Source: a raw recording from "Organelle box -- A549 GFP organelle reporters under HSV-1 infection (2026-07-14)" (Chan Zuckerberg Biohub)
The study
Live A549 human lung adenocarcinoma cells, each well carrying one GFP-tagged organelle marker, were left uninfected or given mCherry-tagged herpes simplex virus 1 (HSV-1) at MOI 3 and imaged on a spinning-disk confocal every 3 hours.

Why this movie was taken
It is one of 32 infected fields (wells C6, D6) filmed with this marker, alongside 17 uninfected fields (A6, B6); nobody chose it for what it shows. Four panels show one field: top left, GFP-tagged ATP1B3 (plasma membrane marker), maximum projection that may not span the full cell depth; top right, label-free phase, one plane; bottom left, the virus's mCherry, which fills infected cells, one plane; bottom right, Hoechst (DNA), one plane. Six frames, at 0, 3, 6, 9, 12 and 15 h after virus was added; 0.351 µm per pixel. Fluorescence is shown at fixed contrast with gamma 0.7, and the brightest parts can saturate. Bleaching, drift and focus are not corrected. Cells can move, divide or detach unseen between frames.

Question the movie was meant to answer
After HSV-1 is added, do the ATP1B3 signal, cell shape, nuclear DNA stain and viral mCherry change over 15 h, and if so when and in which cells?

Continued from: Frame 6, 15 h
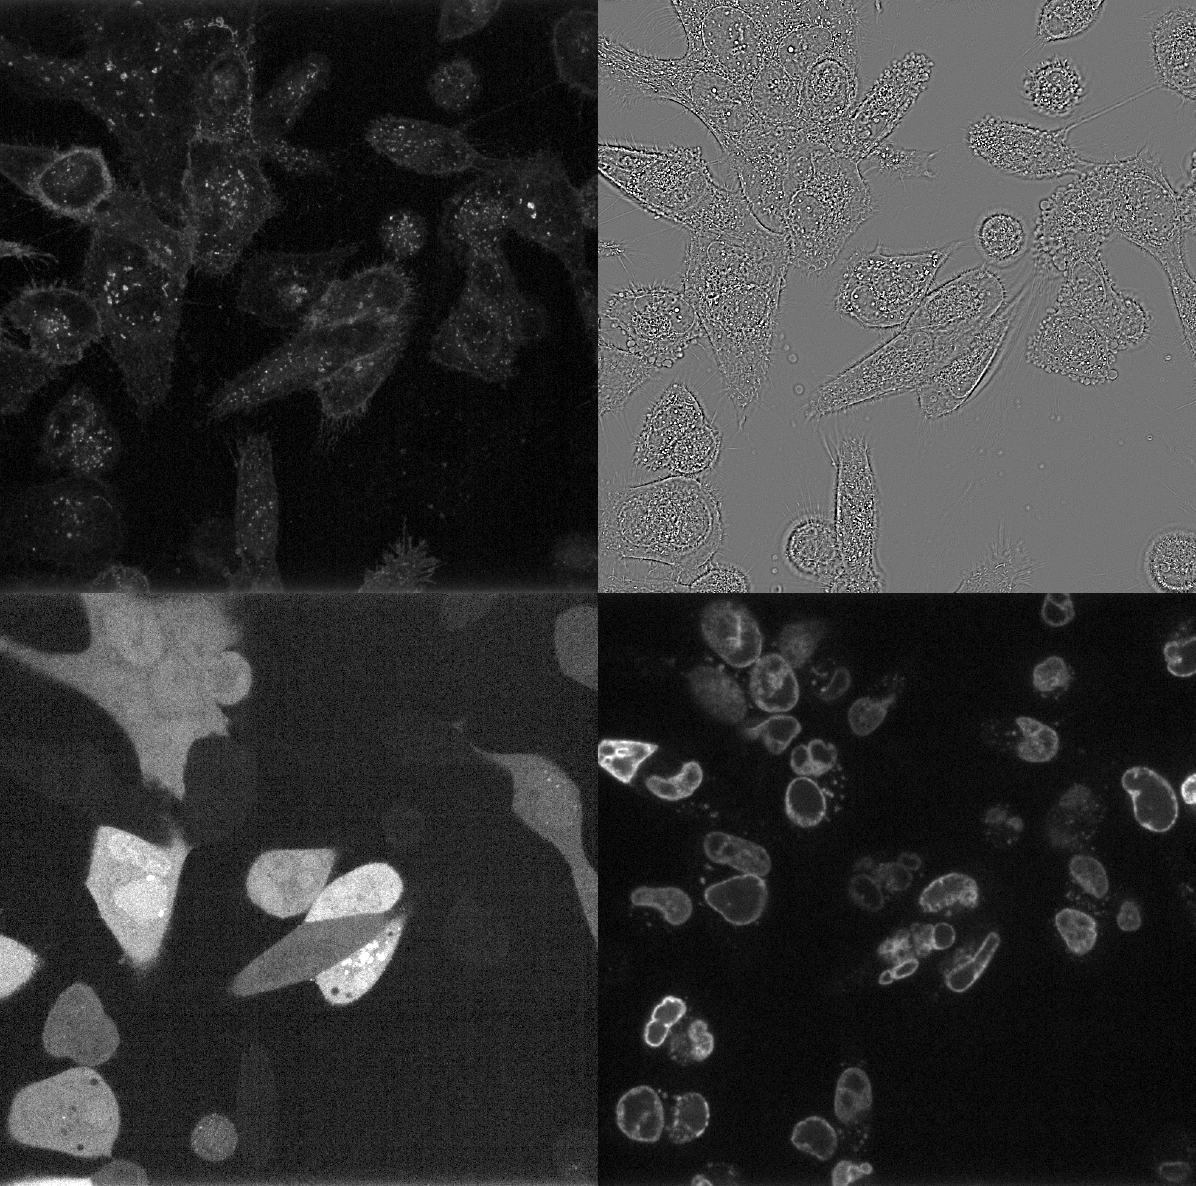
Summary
ATP1B3 is the pump subunit that helps Na⁺/K⁺-ATPase reach the plasma membrane, where it maintains ion gradients. At 0-3 h it covered spread, motile cells and marked their contacts, with no detectable viral mCherry. By 6 h cells were narrowing and separating, with two faintly positive. By 9 h about nine or ten cells were positive, several with DNA in a rim or crescent around a dark nuclear interior. From other work, HSV-1 replication compartments push host chromatin outward in this way (PMC6832731), so this is the likely cause, though no viral DNA marker was imaged.

Between 12 and 15 h positive cells mostly brightened and further cells crossed the detection threshold, probably through later or slower infection, cell-to-cell spread, or both. An upper-left cluster became uniformly positive, as a fused cell would. Many infected cells were still attached at 15 h, some still broad. Abnormal lobed or fragmented nuclei predated detectable infection and occur in uninfected fields, so those are not evidence of viral damage.

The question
All four readouts change. Viral mCherry is absent at 0 and 3 h, faint in two cells at 6 h, plain in some cells at 9 h, then brighter and more widespread at 12 and 15 h. Rimmed DNA is clear in several cells from 9 h and reaches about half of measurable nuclei at 15 h; three uninfected fields showed none, so rims in mCherry-dark cells probably mark infection below detection. Cells retract from 6 h and some round up, without tracking mCherry closely, while uninfected fields closed their gaps and stayed flat. ATP1B3 falls to about 60, 45, 26 and 20% of its starting level at 6, 9, 12 and 15 h, and two other infected fields fall alike; uninfected fields keep 66-88% over the same hours, so bleaching alone cannot explain the loss. It still outlines bright cells. Dark cells in the infected well lose ATP1B3 as much as positive ones, so the loss belongs to the infected culture and may come from undetected infection, cell retraction or the inoculum. Host shutoff (PMC7925104) is a plausible cause, but nothing here measures it.

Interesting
First, the upper-left cluster shares near-uniform mCherry around several nuclei at 12-15 h, with ATP1B3 at its border but little inside, whereas central neighbours keep sharp differences. A lower-left profile with two nuclei at one mCherry level suggests fusion as early as 9 h. Fusion is likely but unproven, since overlap or similar expression could mimic it. Photobleaching one part and watching the rest would test for shared cytoplasm; blocking viral gB or gD should prevent fusion.

Second, one cell beside that cluster had a rimmed nucleus at 12 h while mCherry-dark, then became faintly positive at 15 h. DNA reorganisation may precede detectable reporter. The absence of rims in uninfected fields supports this, but it rests on one cell and one focal plane. ICP8 or viral DNA labelling with more frequent imaging would test it.

Third, mCherry gathers into growing puncta in one central cell (9-15 h), but into both nuclei and adjacent bodies in the binucleate profile (15 h). Lysosomal accumulation, viral assemblies or reporter aggregation are possible. The pattern is clear, its cause uncertain; LAMP1 and capsid staining, plus free mCherry as a control, would help.

